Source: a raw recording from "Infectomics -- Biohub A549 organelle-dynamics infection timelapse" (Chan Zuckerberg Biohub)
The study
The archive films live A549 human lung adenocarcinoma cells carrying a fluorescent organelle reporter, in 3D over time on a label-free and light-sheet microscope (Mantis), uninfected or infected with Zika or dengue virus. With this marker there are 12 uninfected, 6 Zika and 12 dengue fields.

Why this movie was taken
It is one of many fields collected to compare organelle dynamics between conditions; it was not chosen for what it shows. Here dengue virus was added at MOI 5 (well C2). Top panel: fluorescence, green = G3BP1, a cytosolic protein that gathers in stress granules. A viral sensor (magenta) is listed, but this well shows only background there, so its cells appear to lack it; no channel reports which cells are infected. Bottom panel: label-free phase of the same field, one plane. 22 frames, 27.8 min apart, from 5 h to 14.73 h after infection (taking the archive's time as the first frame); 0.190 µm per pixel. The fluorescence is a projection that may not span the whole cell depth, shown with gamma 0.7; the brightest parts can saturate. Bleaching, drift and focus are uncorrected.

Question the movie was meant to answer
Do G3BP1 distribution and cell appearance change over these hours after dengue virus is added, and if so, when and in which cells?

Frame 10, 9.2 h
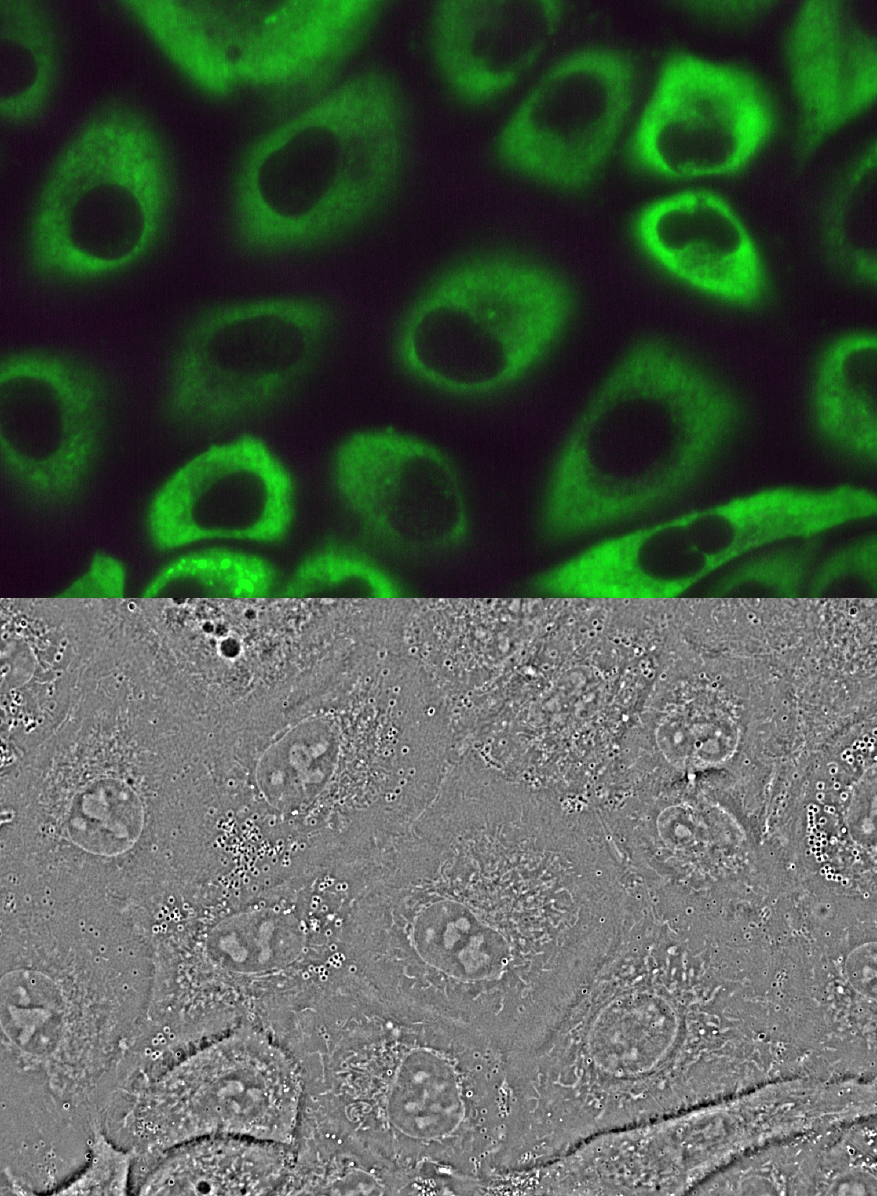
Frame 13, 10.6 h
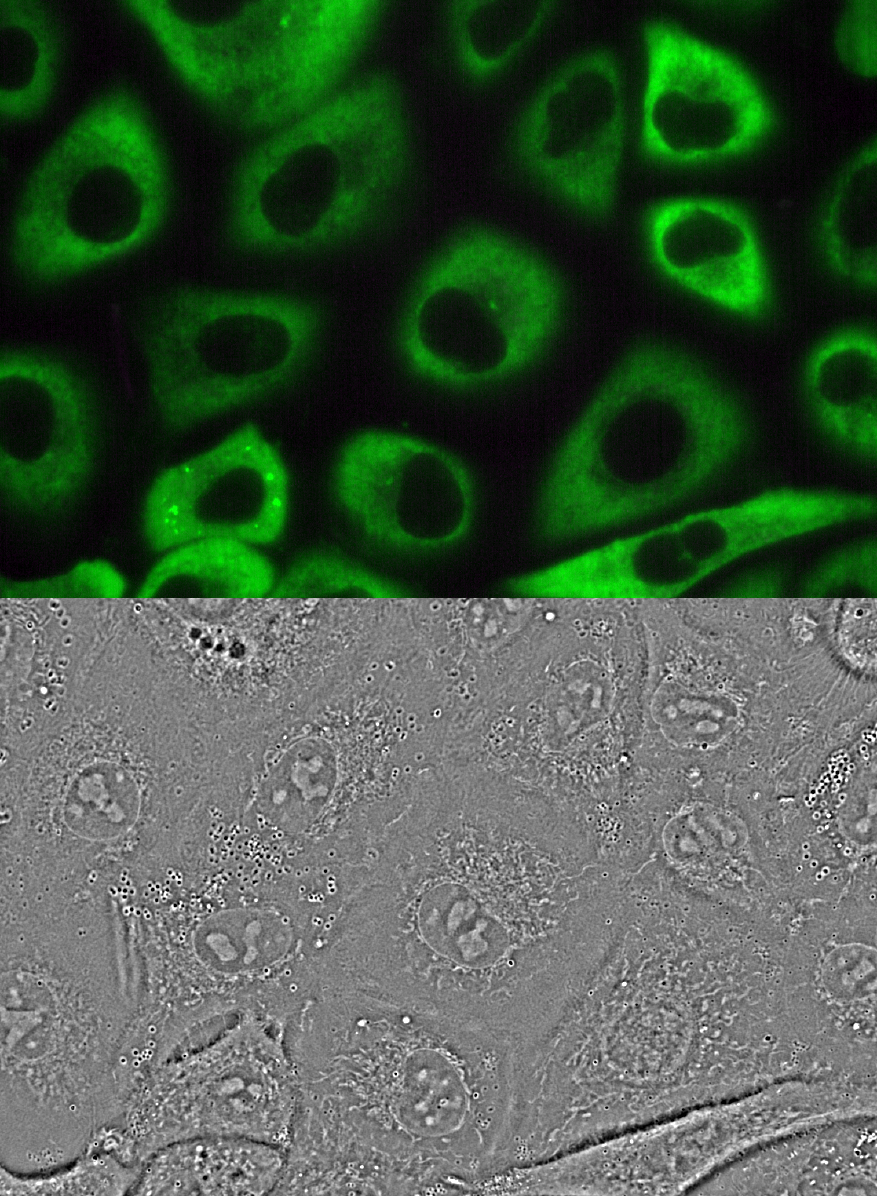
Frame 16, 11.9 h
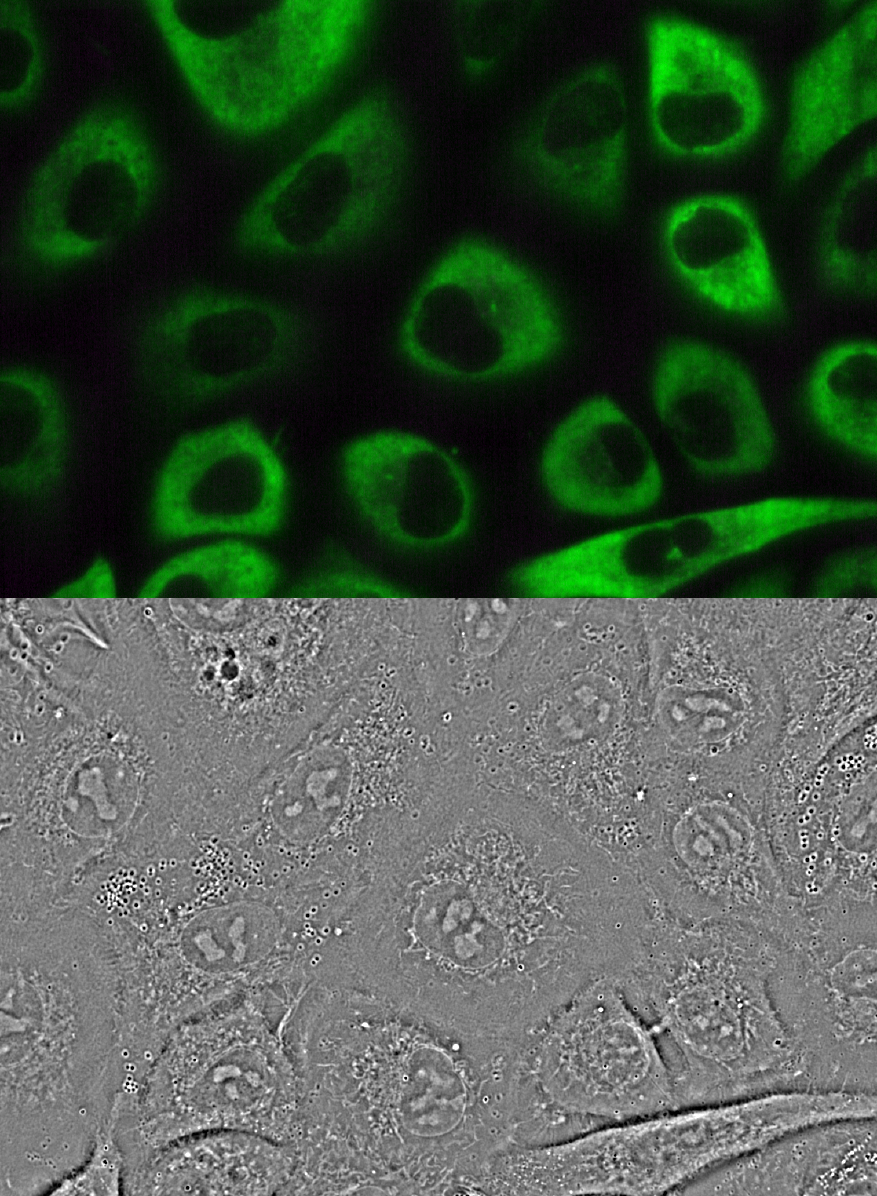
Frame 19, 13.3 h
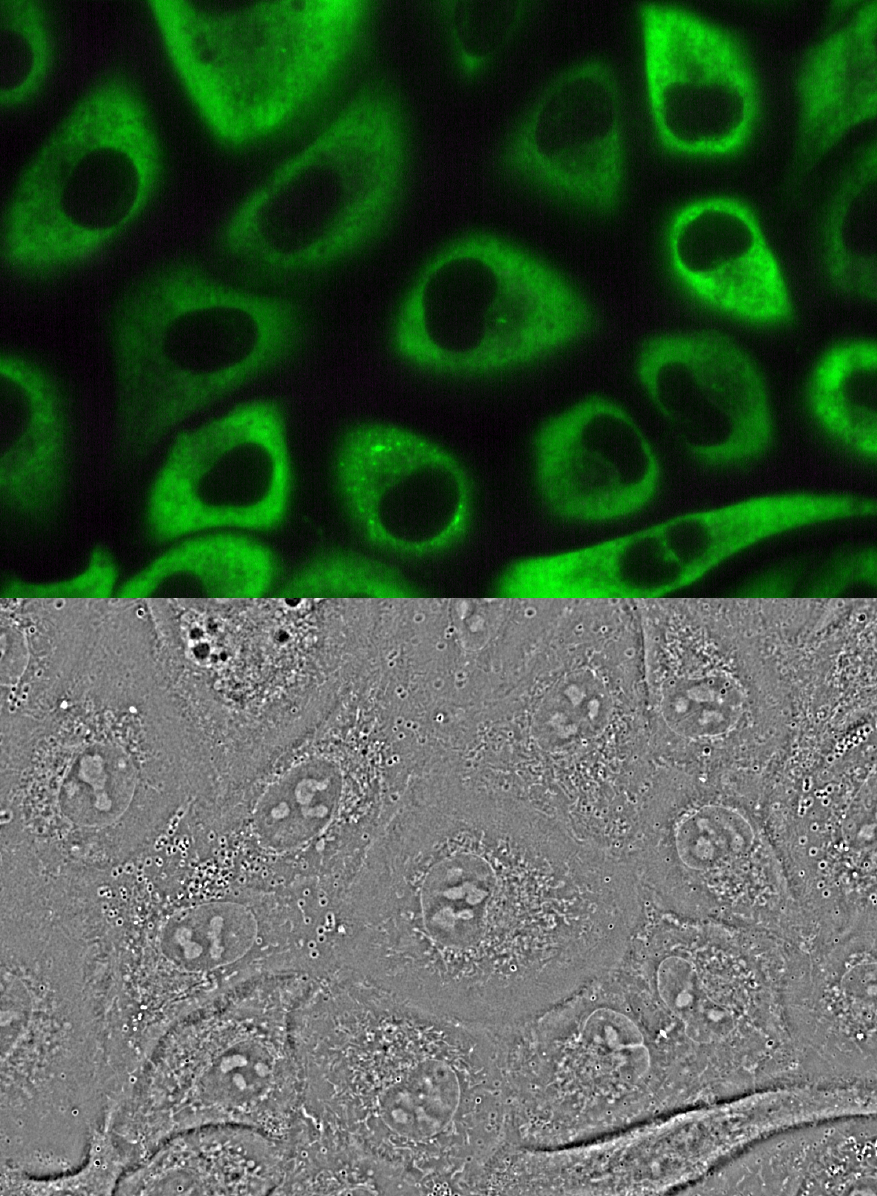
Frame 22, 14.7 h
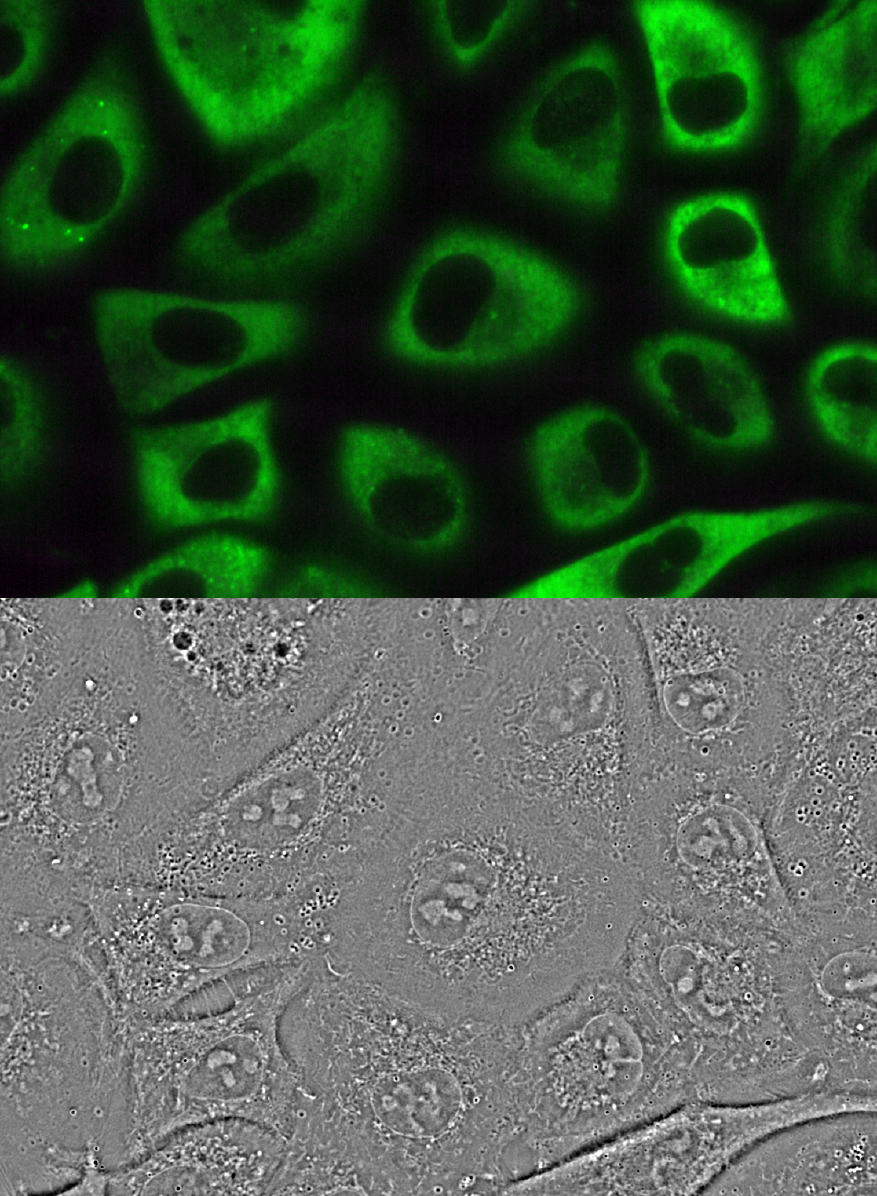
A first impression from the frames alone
Single cells enter and leave G3BP1 granule episodes out of step with each other. Seen: G3BP1 goes from smooth to punctate at about 8.2, 10.6, 12.9 and 13.8 h in four cells, and the first two return to nearly smooth within about 1 to 2 h while most neighbours stay dispersed. Known: eIF2α phosphorylation opposed by GADD34 can make granules cycle in other virus-infected cells. Inference: each cell crosses a threshold at its own time, possibly when viral RNA is sensed. Dengue is often described as limiting granules, so brief escapes that fixed time points would miss are worth quantifying.

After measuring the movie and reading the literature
Dengue-exposed cells flash stress granules at different times
In a dish given dengue virus, 5 of about 18 lung cells gathered the protein G3BP1 into bright granules, each at its own time; three of them lost the granules again within about two and a half hours, and whether the virus causes this is not yet tested.

What cannot be answered comes first. Nothing in these movies measures eIF2a, PKR, GADD34, viral RNA or a second granule protein, and infection is unreported in this well. Only 3 dengue, 2 uninfected and 1 Zika field were examined, by unblinded eye. Cause and mechanism are therefore untested.

What is seen: G3BP1 normally fills the cytoplasm and collects into stress granules when translation initiation is blocked. Here 5 of about 18 cells turn granular, out of step. The lower-edge cell is granular at 8.2-9.6 h (4-11 spots against 0-1 before), then smooth, then granular again at 14.7 h. The cell above it follows at 10.6-11.0 h and is nearly clear by 11.5 h. A corner cell flashes for about one frame at 12.4 h. The lower-centre cell rises from 12.9 h and is fading at the end; the left cell is on from 13.8 h to the end. So 3 of 5 reverse and 1 of 5 appears to repeat. The first reader's description holds; the possible repeat was missed, and rests on one frame of a cell at the border.

Both other dengue fields show onsets: 1 cell in the same well and 3 in well C4, of which 1 nearly clears. In all, 9 of about 59 dengue-exposed cells become granular and 4 of 9 clear. I saw none in about 25 uninfected and 9 Zika cells, but some control frames were viewed only by the scan.

Several measurements do not help the case. Whole-field counts show no difference. The cluster scan fires in as many frames of one uninfected movie as here. The excess measure is noisy for some cells. The sensor in C4 was clearly nuclear beforehand in only 1 of 3 granular cells, and at least 2 sensor-bright cells lack granules.

Could the projection make this? Granules leaving the projected depth could mimic dissolution, so single-frame changes are least secure. Against it, neighbours do not change in the same frames and the first cell stays smooth for ten frames. Saturation and bleed-through are not the cause.

The best explanation is stress-granule-type condensation, likelier than not raised by dengue, possibly switched on and off by the integrated stress response. RNase L bodies, bystander signalling and spontaneous granules remain open.

In kind it is known: Roth et al. cite 'few sporadically oscillating SGs' in dengue-infected Huh7 cells (PMC5225315). What is left as new is the A549 case and its time course from 8 h. Blinded per-cell scoring of all 30 fields is the next test.

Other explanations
1. RNase L-dependent bodies (about 12%, chiefly C): form in A549, contain G3BP1, do not need PKR/eIF2a (PMC7008361). Against: larger granules in A, B, D and full reversal in A and B. Not excluded without PABPC1/P-body markers.
2. Spontaneous, reporter or imaging-stress granules (about 15%). Against: none by eye in two uninfected fields, including very bright cells. Not excluded: few fields, some frames not viewed, different wells and density.
3. Paracrine/bystander granules in uninfected cells (about 10%; PMC8976915, abstract only). A and B adjoin and follow each other, but C, D, E are scattered. Infection in C2 is unreported.
4. Focus or projection depth (about 7%): granules could move out of the projected depth and look dissolved. Neighbours do not change in the same frames, and A stays smooth for 10 frames, but single-frame losses or gains (E, A at frame 22) are the least secure.
5. Autofluorescence or bleed-through (under 3%): no red counterpart.
6. Mitosis: A-D do not divide in the window; dividing cells stay smooth in the frames viewed.
One uninfected cell does carry specks at its thin edge from about frame 15; judged peripheral debris, but this is a judgement.

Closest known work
Nearest opened: PMC5225315 (Roth 2017, passages). It states that its authors 'found previously that infection of Huh7 cells with DENV induced few sporadically oscillating SGs', citing Ruggieri 2012. Same: dengue, sporadic, oscillating granules. Different: Huh7, not A549; its own fixed-cell analysis detected no eIF3B granules in DENV-infected Huh7 and reports suppression of arsenite granules. Left as new: A549, a per-cell time course from 8.2 h.
PMC3873964 (Ruggieri 2012; NOT opened, seen as reference 56): probable direct precedent; its dengue data are unverified here.
PMC10653888 (passages): A549; PKR-dependent eIF2a phosphorylation after 12 h, peaking at 24 h, with DENV4/ZIKV; calls for live imaging. No G3BP1 time course in the passages read.
PMC7008361 (passages): RNase L bodies and SGs live in A549 after poly(I:C); cites the GADD34 model of periodic SG disassembly.
PMC8976915, PMC6613768, PMC8857493 (abstracts/openings only): bystander granules; flaviviruses limit or disassemble SGs.

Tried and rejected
Whole-field spot counts: no separation of dengue from control. Cluster scan: finds the episodes but fires as often in one uninfected movie (16 frames each), through edges, juxtanuclear spots and texture; not every single-frame control hit was viewed enlarged. Excess-signal measure: clear for A, B (frames 13-14) and C, noisy elsewhere. First spot script printed nothing. A wave from A to B to C: three neighbours are too few, with D and E far away. 'Granules follow the sensor by 4 h': dropped as a general claim, 1 of 3 cells. No paper by the archive's authors found.

